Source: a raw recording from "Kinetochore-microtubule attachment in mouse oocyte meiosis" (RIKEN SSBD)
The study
The authors ask how the stability of kinetochore-microtubule attachments is regulated in time and space during meiosis I in mouse oocytes, looking at kinases and phosphatases that act at kinetochores.

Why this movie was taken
It is one of a set of recordings of oocytes expressing different PP2A regulatory subunits (B56, B55 or PR72), each fused to three mEGFPs, apparently to compare where the subunits localize. This one is B56, according to the folder name; the isoform is not given. No drug or other treatment is mentioned. Left panel: confocal fluorescence, maximum projection of 17 planes 1.5 µm apart, so depth is lost; green is the fusion, magenta is H2B-mCherry (chromosomes). Right panel: transmitted light, middle plane only. Field 30 µm; 66 frames about 15 min apart, 0 to 976 min. Time zero is the start of this record; the meiotic stage then is not recorded. Contrast is fixed for this movie alone, so weak green may be mostly background and brightness cannot be compared between movies. Bleaching is uncorrected. One frame is missing and black. Whole-field jumps are probably re-centring of the microscope.

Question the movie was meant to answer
Where, if anywhere, is the B56 fusion concentrated relative to the chromosomes, and does this change over the recording?

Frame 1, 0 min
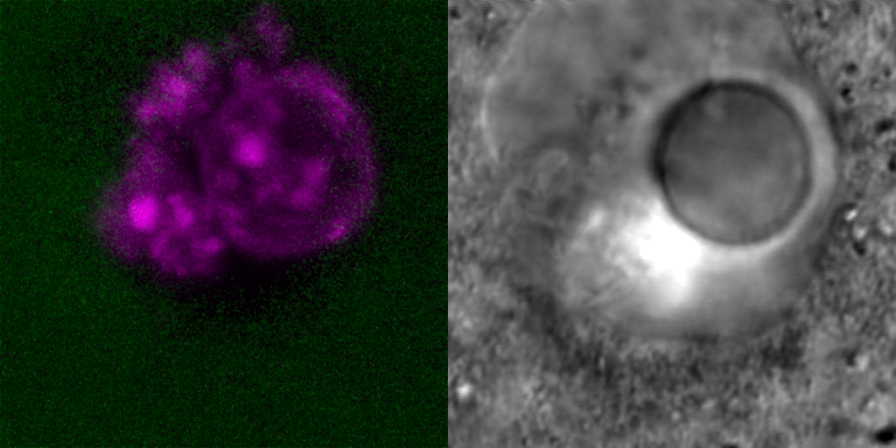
This is a mouse oocyte still in prophase I arrest, its chromosomes enclosed in a large nucleus, the germinal vesicle. Smooth nucleoplasm stands out against granular cytoplasm in transmitted light, with a round nucleolus about 10 µm across inside it. H2B-mCherry shows uncondensed chromatin that partly wraps the nucleolus and extends to one side. Its brightest spots are probably chromocentres, where pericentromeric heterochromatin clusters. No separate bivalents or spindle are visible.

When arrest lifts, Cdk1 activation normally breaks down the nuclear envelope, chromosomes condense into bivalents, and an acentrosomal spindle forms around them. Kinetochores then capture microtubules; Aurora kinases destabilise attachments by phosphorylating outer kinetochore proteins, and phosphatases oppose them. PP2A is directed to its targets by its regulatory subunit. In other cells, B56 binds BubR1 and shugoshin, bringing PP2A to kinetochores and centromeres, where it stabilises attachments and protects cohesin. The recording asks whether B56 gathers at such sites here.

For now, the B56 fusion shows no enrichment on chromatin. Its weak signal is diffuse in the cytoplasm and drops within the germinal vesicle, clearest just beside the chromatin, suggesting nuclear exclusion, although autofluorescence could contribute. If the fusion is mostly cytoplasmic, the envelope probably limits its access to centromeres until breakdown.

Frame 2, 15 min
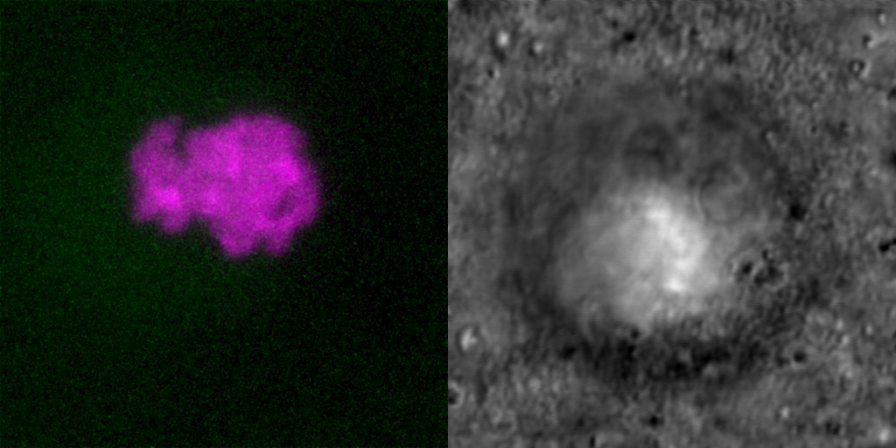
The oocyte has very probably resumed meiosis and broken down its germinal vesicle within this one interval. The large nucleolus is gone, and the nuclear region has lost its crisp edge, leaving a smooth patch with granular cytoplasm along its blurred border. A focus shift alone is unlikely, because the projected H2B-mCherry has also lost its nucleolar outline. In other oocytes, Cdk1 drives this by phosphorylating lamins, nuclear pore proteins and nucleolar components, and probably does so here.

The chromatin has contracted from about 18 µm across to a lobed mass about 12 to 13 µm long. Condensin activity and loss of nuclear and nucleolar anchoring probably both contribute. The lobes may be condensing bivalents, but they are not yet separable.

The B56 fusion has entered the former nuclear space, the strongest sign that the envelope has become permeable. The dark hole around the chromatin is gone, and the signal there is now slightly brighter than in the cytoplasm farther out. This haze is broad and ignores the chromatin's outline, so it may reflect clearer, organelle-poor cytoplasm as much as binding. No foci lie on the chromosomes: access alone has not produced detectable enrichment at centromeres, where docking sites may still be maturing.

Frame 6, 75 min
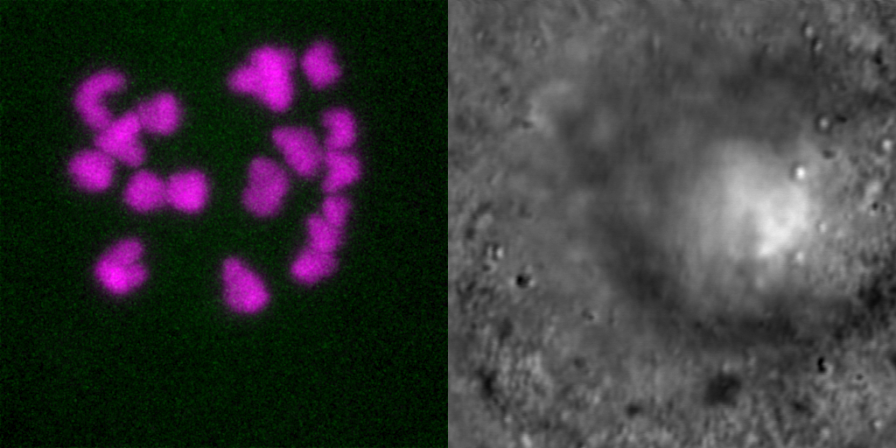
The oocyte has individualised its chromosomes and moved them apart, as expected in early prometaphase I. At 30 min the H2B-mCherry chromatin was still one compact mass about 12 µm across, with stubby rods projecting from it. By 45 min it had resolved into separate condensed bodies, and these now spread over almost 20 µm. Their lobed and bent outlines fit bivalents, homologues joined by chiasmata. Fewer than the expected 20 can be counted, probably because some overlap in projection.

In other mouse oocytes, microtubules form a ball that carries chromosomes to its surface, helped by motors on the arms. The curved row along one side and sparse centre fit this, but the microtubules are unlabelled.

A smooth border persisted on one side at 30 min, but the B56 fusion had already filled the former nuclear space, so this was probably the edge of the organelle-free zone or an envelope remnant, not an intact barrier.

The B56 fusion remains faint and broadly spread between the bivalents, without detectable kinetochore foci. Separation alone has not revealed enrichment, though weak binding could be below the noise.

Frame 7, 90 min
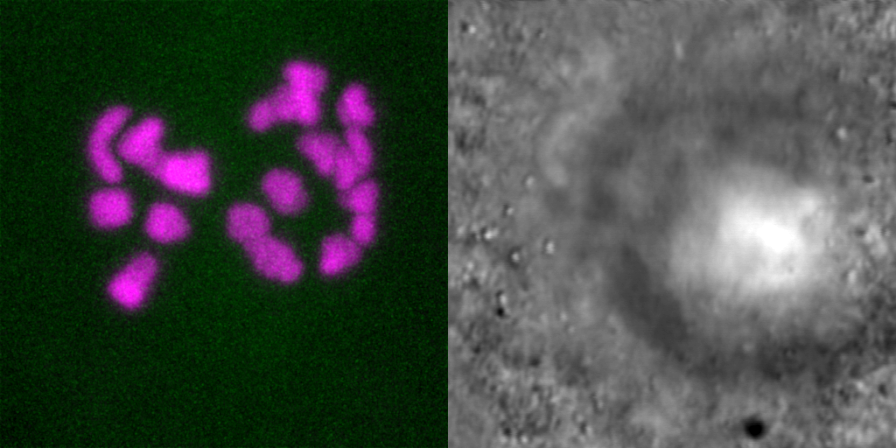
The bivalents are still being rearranged in prometaphase I, without yet gathering toward a common plate. The set keeps its width of about 19 µm, but neighbours regroup: two bodies that touched on one side are no longer a recognisable pair, and others now touch end to end. This suggests local pushing and pulling, probably by transient microtubule contacts and arm motors, before kinetochores hold stable bipolar attachments.

On one side, bivalents form an open loop, as if spread over the surface of a microtubule ball, although about six bodies remain apart on the other side, so any ball has not captured the set symmetrically. The bright patch overlapping the loop in transmitted light is not evidence for the ball: it has lain beside the chromosomes since 15 min, with a blurred outline, and is probably a refractile inclusion out of focus. The wider smooth zone around the set, cleared of granules, is a better candidate for the forming spindle's territory.

The B56 fusion forms a broad haze over that zone, weaker toward the edges of the field. No kinetochore foci appear, so condensed, mobile bivalents still show no detectable enrichment.

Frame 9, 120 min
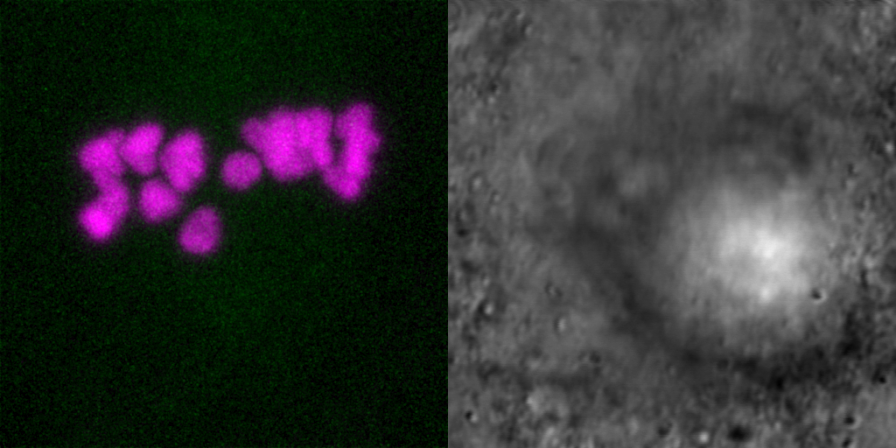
The oocyte is drawing its scattered bivalents into a common band, as expected later in prometaphase I. The set keeps its length of about 20 µm, but its depth falls from about 17 to 11 µm by 105 min, then to about 10 µm. Bivalents now crowd side by side in two groups bridged by one small body, while another still lies off the band.

Narrowing along only one axis suggests a bipolarising spindle rather than general clumping. In other mouse oocytes, KIF11 sorts microtubules while chromosomes congress along the spindle surface to the rim of the future equator, forming a prometaphase belt [PMC12457643]. This band may be such a belt seen edge-on, although no spindle is labelled.

The B56 fusion shows no kinetochore foci. Its faint haze extends on both sides of the band through the smooth cytoplasm, and could be loosely spindle-associated, but it has no sharp outline and uneven background could contribute.

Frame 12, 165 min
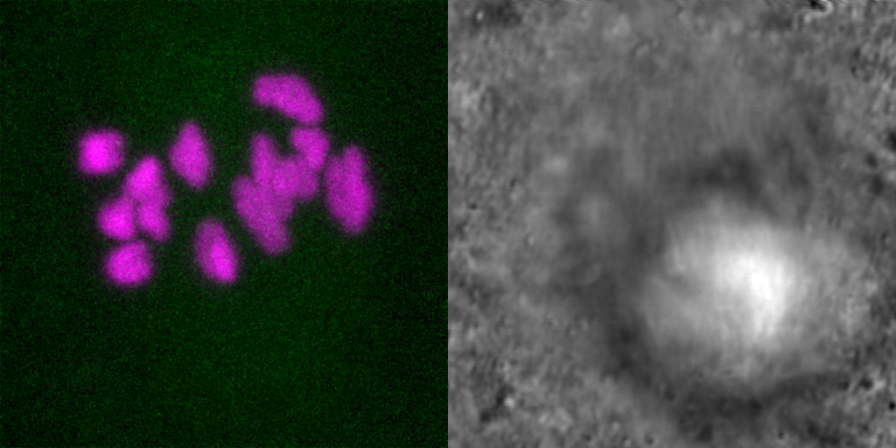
The oocyte has not kept its bivalents in the narrow band. The set stays about 20 µm long, but its depth grows steadily from 10 to about 14 µm as the two crowded groups loosen, one elongated body ends up outside the main group, and others regroup. The narrowing I read as progress toward a plate was therefore temporary, or was a belt seen edge-on that has since tilted; without depth or a labelled spindle, I cannot separate tilt from real dispersal.

Several bivalents now look longer and tapered, mostly lying across the band instead of along it. Microtubules pulling homologous kinetochores toward opposite poles could stretch and orient them this way, but shared direction alone does not prove stable bi-orientation. In other mouse oocytes, early attachments are often unstable and repeatedly corrected, which would fit the continued movement.

The B56 fusion still forms no foci at the bivalents' tips, where pulled kinetochores would be expected. It is at most slightly brighter around the chromosomes, without a clear spindle outline.

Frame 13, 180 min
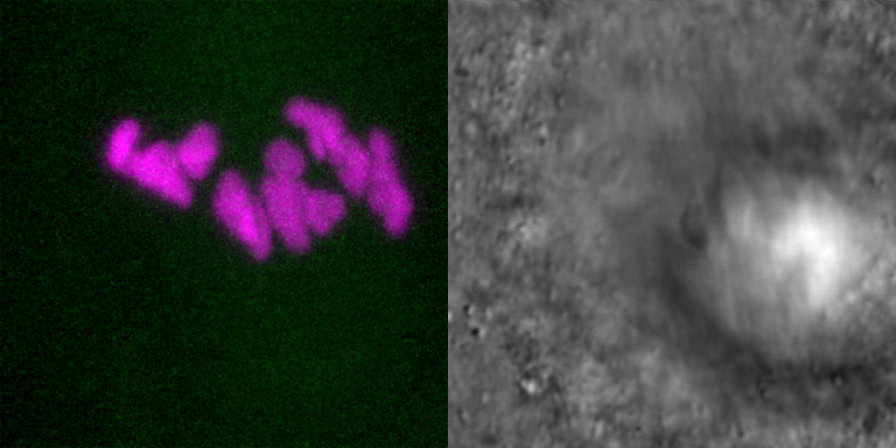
The oocyte has drawn its bivalents back toward a band, reversing the loosening of the previous interval. The set remains about 20 µm long, but its depth falls from about 14 to 11 µm. The rounded bodies at one end have given way to a joined, elongated group, and the outlying body now lies within a chain along the opposite side. Renewed narrowing suggests that the belt fluctuates or rocks on a forming spindle; tilt could account for part of both changes.

Most bivalents now point obliquely across the band in a similar direction, though two at one end lean the other way. Increasing bipolar tension on homologous kinetochores probably aligns them, while the exceptions and the uneven band argue against a settled metaphase plate. Some elongation may simply be rounded bivalents turning side-on.

The B56 fusion still forms no foci at the tapered tips, so even as the bivalents become more aligned, kinetochore enrichment remains undetectable.

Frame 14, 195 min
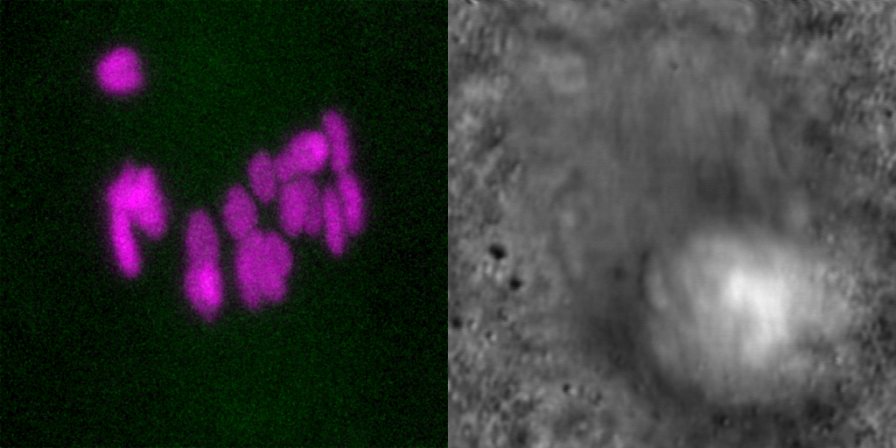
The oocyte has lost one bivalent from its chromosome belt while many of the others align more closely with each other. A rounded body about 3 µm across now lies 8–9 µm from the nearest group's centre, where none was visible before. It lies roughly along the direction in which the remaining bivalents point, suggesting it has moved toward one pole, perhaps through unbalanced attachment. Its compact shape fits low bipolar tension, but an end-on view could look similar.

Most other bivalents have swung from oblique to nearly parallel orientations across the set. Fine striations run the same way through the smooth cytoplasm beside them, supporting a forming bipolar spindle that has turned or reorganised. The main set shortens from about 20 to 17 µm but deepens to about 14 µm and stays staggered, so congression remains incomplete.

The B56 fusion shows no kinetochore foci, even on the displaced bivalent. A faint haze beside the belt could be spindle-associated, but has no clear outline.

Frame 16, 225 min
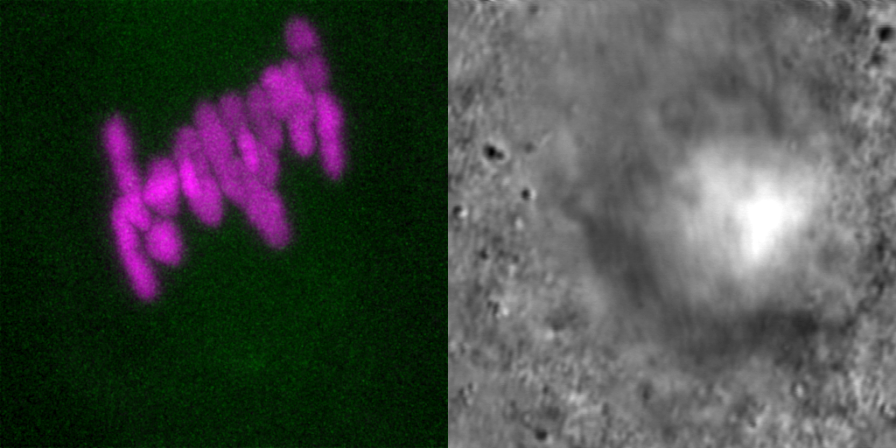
The oocyte has brought its stray bivalent back to the belt and is congressing the set more tightly. The stray's gap to the nearest group shrinks from about 4 to 2 µm by 210 min, when the body looks bent into a C, and it now touches the group as a rod about 6 µm long. This return and stretching fit a monopolar or lateral attachment being corrected to bi-orientation, with tension now pulling its homologues apart; rotation into side view could add to the change.

Most other bivalents now lie almost parallel, packed side by side and roughly perpendicular to the belt, strengthening the case for a bipolar spindle. A few still protrude on either side, so this is late prometaphase rather than a finished plate.

The B56 fusion still forms no kinetochore foci, including on the returned bivalent. A very faint patch lies about 13 µm from the belt along the bivalents' axis, with a similar one near there at 210 min; it could mark a spindle pole, but is barely above background.

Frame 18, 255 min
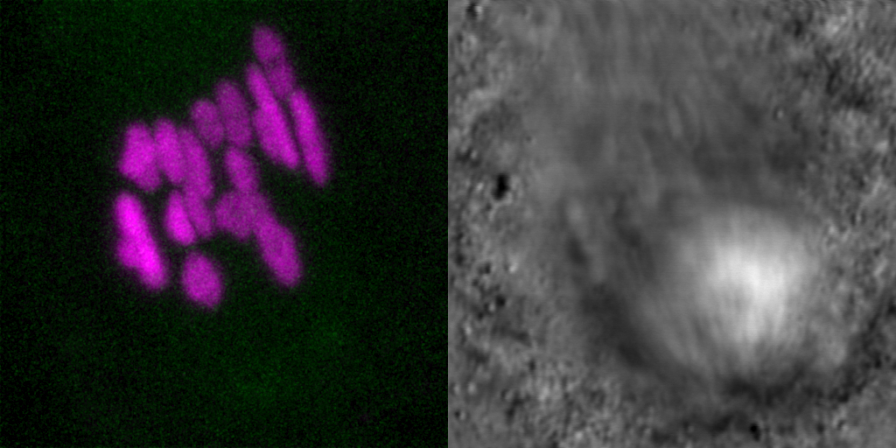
The oocyte has not held the tight belt: its bivalents have opened into two rows, while nearly all keep the same parallel orientation. By 240 min a clear gap separates the rows, whose centres now lie roughly 6–9 µm apart, and at 255 min several bodies partly bridge it. Preserved alignment argues against a loss of spindle bipolarity. The rows are probably the near and far sides of a ring-like belt that has tilted, though some bivalents may truly have shifted along the spindle. My reading of tighter congression at 225 min may therefore have been partly a viewing effect.

Fibrous striations now run through much of the smooth zone, the strongest sign yet of a spindle, probably bipolar.

The B56 fusion shows two changes close to its detection limit. A few faint spots now lie on the bivalents, slightly more often than in equally bright cytoplasm; they may be the first kinetochore or centromere signal, but one frame cannot settle it. Faint patches about 13–14 µm from the belt, on the side reached by the bivalents' axis, have recurred since 210 min. They favour pole-associated signal, though autofluorescent material gathered there remains possible.

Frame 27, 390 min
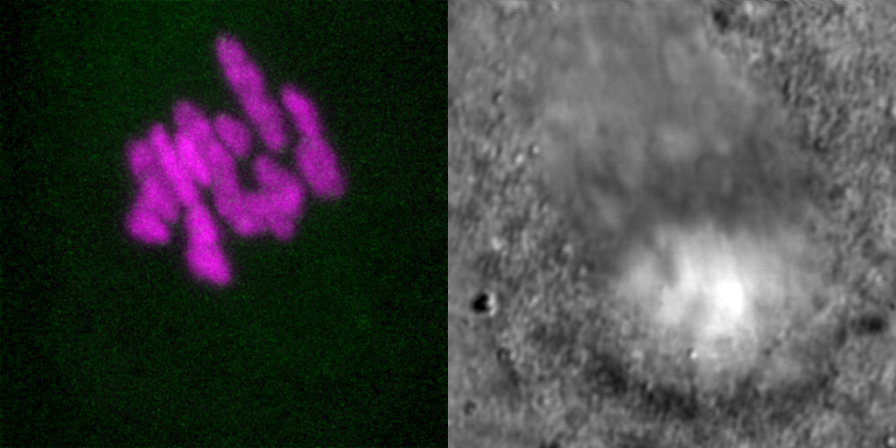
The oocyte is holding its bivalents in a dynamic belt rather than settling them into a flat plate or starting anaphase I, and the B56 fusion has begun to collect on them. The two rows had partly merged by 270 min and formed a compact oblique band at 300 min; the set then opened around a gap by 360 min, which is smaller at 390 min. Nearly all bivalents keep a similar orientation, and no two chromosome sets move apart. The recurring hollow supports a tilted ring-like belt, although some bivalents may also shift along the spindle.

Faint B56 spots on the bivalents become more frequent through this period, reaching about 10–12 per frame by 345–390 min, several times denser than in equally bright cytoplasm. They do not follow H2B intensity, so bleed-through is unlikely. They are probably kinetochores or centromeres, but no marker confirms this. In other mouse oocytes, PP2A-B56 accumulates at kinetochores during metaphase I and outbalances Aurora B/C independently of tension [PMC7072534]. The same gradual loading would let attachments stabilise here while chiasmata resist the pull.

Faint patches also recur 12–15 µm from the set on both sides along the bivalents' axis, consistent with weak signal near the spindle poles.

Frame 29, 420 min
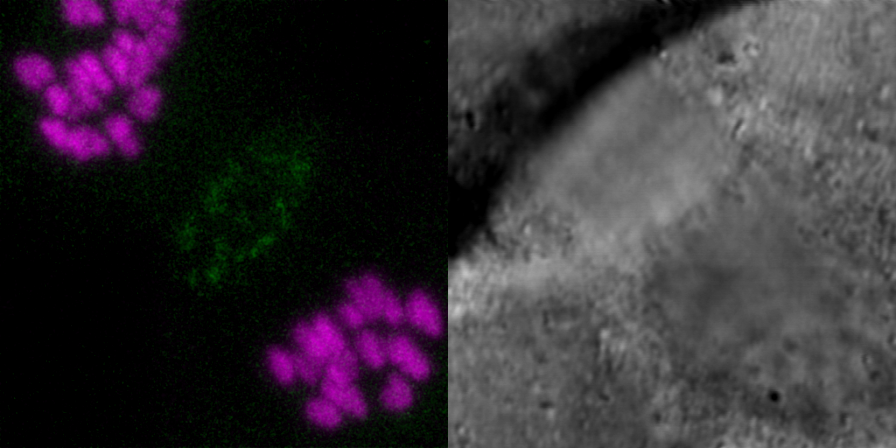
The oocyte has entered anaphase I and separated its homologues, within a single 15-minute interval. At 405 min the bivalents still formed one set, lying nearly parallel and less staggered. Now two clusters of compact bodies lie about 25 µm apart, centre to centre. APC/C activation and separase cleavage of arm cohesin probably released the chiasmata; these bodies are probably dyads, whose sisters are normally held by protected centromeric cohesin. One cluster overlaps a curved edge, apparently the cortex, suggesting that polar body extrusion is under way, though its completion cannot be judged.

The B56 fusion now shows its strongest concentration so far, between the clusters instead of on chromosomes. Broken strands outline a hollow oval about 11–12 µm long across the spindle axis, probably a midzone ring seen obliquely. In mitotic cells, PP2A-B56 and the kinesin KIF4A act together at the anaphase central spindle [PMC7108865]; falling Cdk1 activity might permit similar recruitment here. Accumulated autofluorescent organelles remain a less likely explanation.

The faint spots still present on bivalents at 405 min are no longer detectable on the dyads. B56 may leave kinetochores as the midzone fills, but the darker background of this frame makes weak spots harder to see.

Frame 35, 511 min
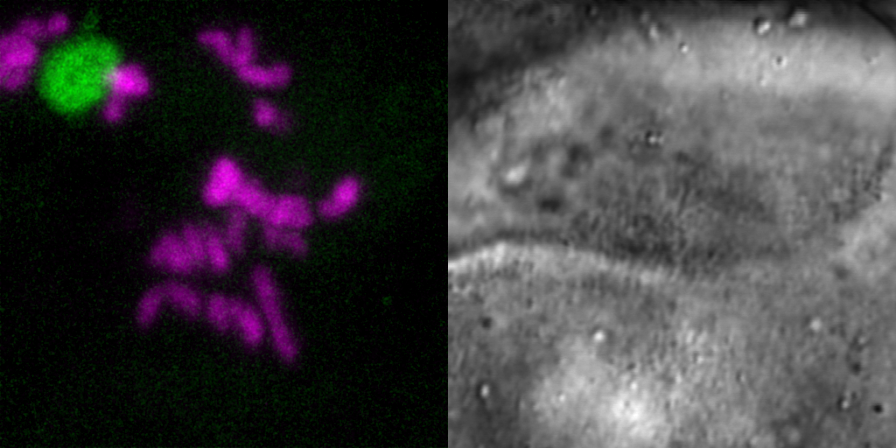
The oocyte has furrowed and pushed out its first polar body, and the B56 fusion has gathered at the bridge between the two cells. By 435 min the hollow oval is a bright, solid disc about 6 µm long and 2 µm thick, as expected when a constricting furrow bundles the midzone into a midbody. The disc then turns face-on, appearing about 5 µm wide, and persists at 511 min, making autofluorescence very unlikely. In mitotic cells B56 binds midzone proteins such as KIF4A, so this is probably docking there. Abscission cannot be judged.

Polar body chromosomes scatter to both sides of the midbody by 450 min. The oocyte's own set stays compact until about 480 min, then loosens into rods, probably as a meiosis II spindle forms without an intervening nucleus. By 511 min it overlaps the new cell boundary in projection and touches scattered bodies from the far side, so the two sets can no longer be fully told apart. A rod about 6 µm long could be a dyad whose sisters are pulled apart, or two dyads overlapping. The B56 fusion shows no spots on the chromosomes; the overlap at the disc's rim is probably projection.

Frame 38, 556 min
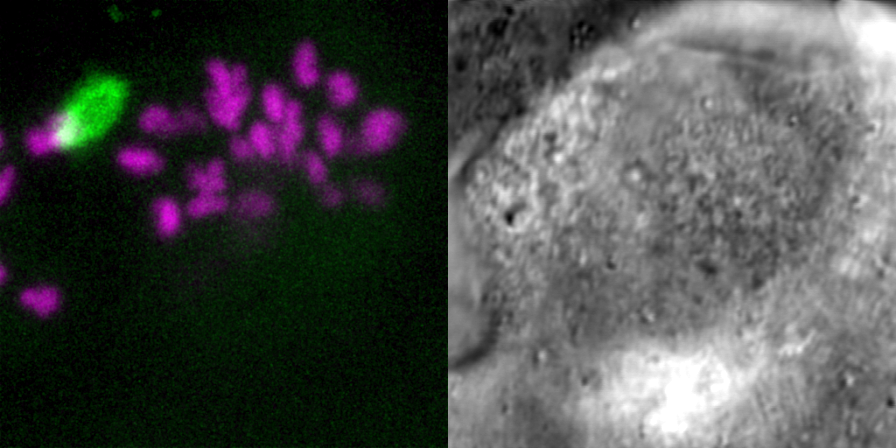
The chromosomes have loosened into separate, compact bodies without forming a plate. The rods and clumps of 511–526 min come apart by 541 min, and by 556 min about 20 oval bodies, mostly 2–3 µm long, spread over roughly 19 by 12 µm. The number matches one set of dyads, but it is probably a mixture: the larger, looser group away from the midbody continues the oocyte's own set, while several bodies nearest the midbody are probably polar body chromosomes that came to overlap it in projection around 511–526 min. The 6 µm rod has no counterpart now, so overlap explains it better than sisters under tension. Mixed orientations within the larger group suggest weak or unstable attachments, as in prometaphase II.

These bodies overlap a rounded bulge, about 25 µm across, with a curved cleft at one side, so depth rather than position must separate the two cells here.

The B56 fusion stays in the midbody disc, now about 6 by 3 µm as it tilts, so abscission, if it has happened, has not dismantled it. Faint specks beyond it could be midbody material or autofluorescent debris. The separated chromosomes show no B56 spots; the overlap at the disc's end is probably projection.

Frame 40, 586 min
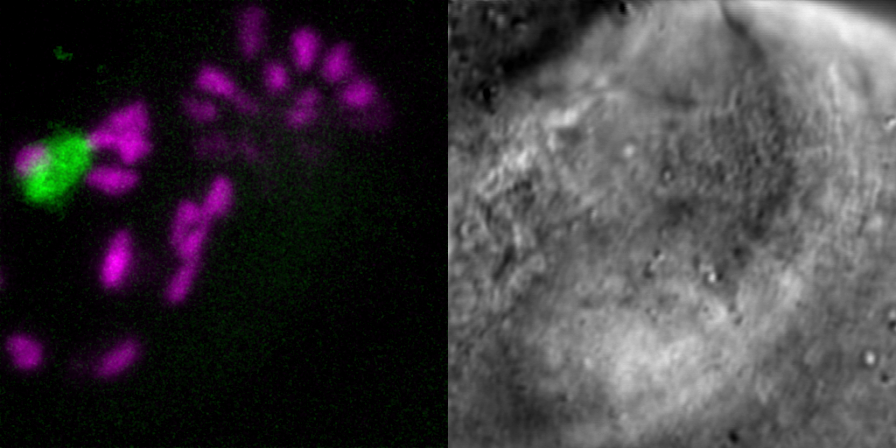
The oocyte's chromosomes and those of the polar body are parting in the view, as the two cells shift relative to each other. By 571 min the crowd of about 20 bodies had divided into an arc of compact bodies and a looser group nearer the midbody, with a gap between them. The group near the midbody keeps its place beside that bridge, with rods lying end to end in a 7 µm chain at 586 min, as expected for polar body chromosomes that are not aligned. The arc shifts independently and some of its bodies fade, so this set is probably the oocyte's and is partly leaving the imaged depth.

Within the arc, several rods point outward like the rim of a rosette. Nearly three hours after anaphase, an oocyte would normally be gathering its dyads on a new spindle, and a plate seen obliquely would look like this. Incomplete congression remains possible, because only part of the set is visible.

The B56 fusion stays concentrated in the midbody disc, about 5.5 by 3 µm. Chromosomes touching it probably overlap in projection; even isolated ones show no B56 spots.

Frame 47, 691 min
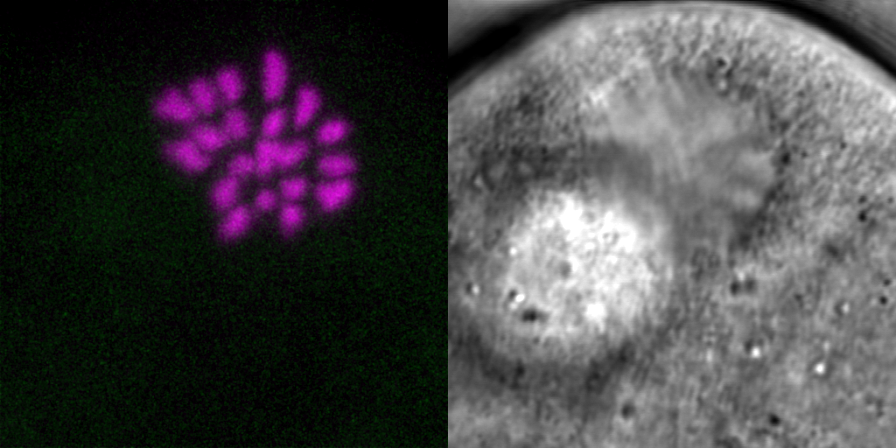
The oocyte now shows what is probably its meiosis II chromosome set, seen down or obliquely to the spindle axis. About 20 separate bodies, fitting one complete set of dyads, form a rosette about 13 µm across, with many outer ones pointing outward, as the visible arc already did at 586 min. They lie near the cortex in a smooth, striated zone bordered by granular cytoplasm, as expected for a spindle excluding organelles. A face-on metaphase II plate would look like this, but without depth late prometaphase II remains possible.

The sudden appearance is not rapid congression: the chromosomes had drifted out of the imaged volume, and a refocus probably recovered them where faint bodies already showed at 676 min. The same refocus turned the long-standing blurred bright patch into a round, bounded body beside the spindle, probably a vacuole or injected droplet in the oocyte.

The B56 fusion stayed in the midbody disc until that left view after 646 min, so its absence now does not show disassembly. The dyads show no B56 spots, although the background of this frame is dim.

